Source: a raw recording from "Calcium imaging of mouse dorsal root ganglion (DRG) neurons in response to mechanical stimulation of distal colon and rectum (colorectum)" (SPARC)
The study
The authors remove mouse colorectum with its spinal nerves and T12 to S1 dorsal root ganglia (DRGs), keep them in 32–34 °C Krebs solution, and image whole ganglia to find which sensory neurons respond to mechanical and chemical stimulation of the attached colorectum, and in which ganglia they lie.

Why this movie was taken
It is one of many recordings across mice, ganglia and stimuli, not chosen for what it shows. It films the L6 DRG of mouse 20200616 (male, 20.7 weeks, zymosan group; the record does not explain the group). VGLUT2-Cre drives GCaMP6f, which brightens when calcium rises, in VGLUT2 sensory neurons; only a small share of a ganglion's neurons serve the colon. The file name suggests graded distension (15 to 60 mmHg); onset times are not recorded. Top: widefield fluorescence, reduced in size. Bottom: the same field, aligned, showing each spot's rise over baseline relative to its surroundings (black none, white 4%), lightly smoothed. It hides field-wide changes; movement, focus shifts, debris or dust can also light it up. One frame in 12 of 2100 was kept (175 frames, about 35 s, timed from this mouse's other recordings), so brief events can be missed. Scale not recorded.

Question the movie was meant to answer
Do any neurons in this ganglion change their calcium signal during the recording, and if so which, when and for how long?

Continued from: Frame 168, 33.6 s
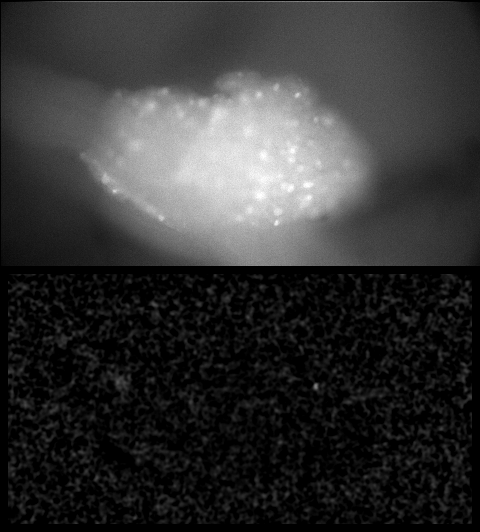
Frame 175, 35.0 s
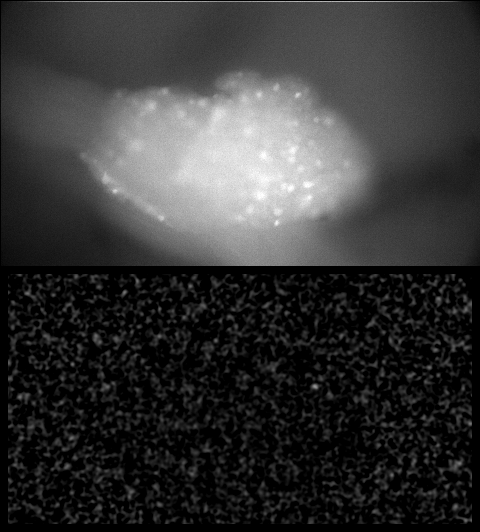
The neuron in the ganglion's sparser end has very probably fired another brief burst. Its calcium signal is near noise at 33.6 s, about 1.9% at 33.8 s, near the top of the 4% range at 34.0 to 34.2 s, then 1.5% by 34.6 s and close to noise by 35.0 s. This quick rise and rounded fall within about a second, in one compact soma with no dark partner, fits a few closely spaced spikes followed by calcium clearance. It is the same cell as in the earlier bursts here, judging by position. The ganglion is not displaced, so this firing looks unrelated to stretch.

The small bright soma is still raised, at 1 to 1.5%, having faded slowly from about 2.1% at 24.3 s. Overall, one neuron stands apart: the upper-margin cell fired in four bouts of about 4 to 6 s, each during one of the four displacements of the ganglion, and has been silent since. The mid-ganglion, clustered and sparser-end neurons fired on schedules of their own, while most visible somata stayed within noise. Pressure was not recorded, so the displacements are only an indirect sign of distension.

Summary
The L6 ganglion houses VGLUT2 sensory somata. When spikes from peripheral endings invade a soma, calcium enters through voltage-gated channels and GCaMP6f brightens; pumps and buffers then clear it. Most visible somata stayed within noise. The ganglion was slightly displaced four times, at about 4.7 to 9.6, 11.4 to 16.1, 17.9 to 22.6 and 24.3 to 29.1 s. A dim neuron at the upper margin fired in four matching bouts, at about 5.6 to 9.6, 11.9 to 16.1, 18.0 to 23.5 and 24.4 to 30 s. Three others fired on their own schedules: a mid-ganglion neuron (about 3 to 5.5 and 10.7 to 15.5 s), a neuron among the clustered somata (strong from about 19.2 to 23.7 and 28.3 to 33 s), and a sparser-end neuron in brief bursts (near 13, 17, 30, 32 and 34 s). A hazy, probably deep source near the far margin rose from about 3 to 8.4 s.

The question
Yes. Four neurons very probably changed their calcium signal, each more than once and always at its own fixed position: upper-margin, mid-ganglion, clustered and sparser-end, for about half a second to six seconds at a time. The deep far-margin source is probable. A small bright soma rose slowly from about 16 s to 2.1% near 24 s and was still raised at the end; slow firing, a calcium rise or focus drift could explain it. A small spot beside the clustered somata, weakly raised from about 5 to 11 s, is a candidate. Spots and streaks that appeared and vanished with the displacement of 24.3 to 29.1 s are movement. The upper-margin neuron is the best candidate for a distension response: four displacements of about 5 s match the four 5 s pressure steps used in this preparation (PMC6513768). Pressure itself is not recorded, so this link is inferred.

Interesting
1. The upper-margin neuron was on average 3.6% brighter during the displacements than between them; no other ganglion position sampled differed by more than 1%. Movement is a poor explanation: its spot has no dark partner, its bright neighbour barely changed, and its signal decayed for about a second after the ganglion moved back at 22.6 and 29.1 s. The same site brightened in four similar bouts in a second distension recording, and through most of a recording with flow along the colorectal lining. An afferent answering all pressure levels and also shear would be classed as muscular-mucosal (PMC6513768). Fairly sure of the timing; less sure of the class. Recorded pressure and a calcium-independent reference dye would settle it.

2. The mid-ganglion neuron began before the first two displacements, and the sparser-end neuron burst mostly between or after them. Spontaneous firing, seen in DRG neurons of inflamed mice (PMC11017743), or input from another organ could explain them. The clustered neuron began 1 and 4 s into two displacements, so delayed responses to stretch are possible for it. Repeats without distension, and cutting the colonic nerve branches, would separate these.

3. The four firing neurons had no standing bright soma beneath them, while most bright somata stayed silent. Resting brightness may be a poor guide to excitability, although a fixed calcium rise gives a smaller percentage change over a bright baseline. Moderately sure. High potassium would show whether bright cells can respond.

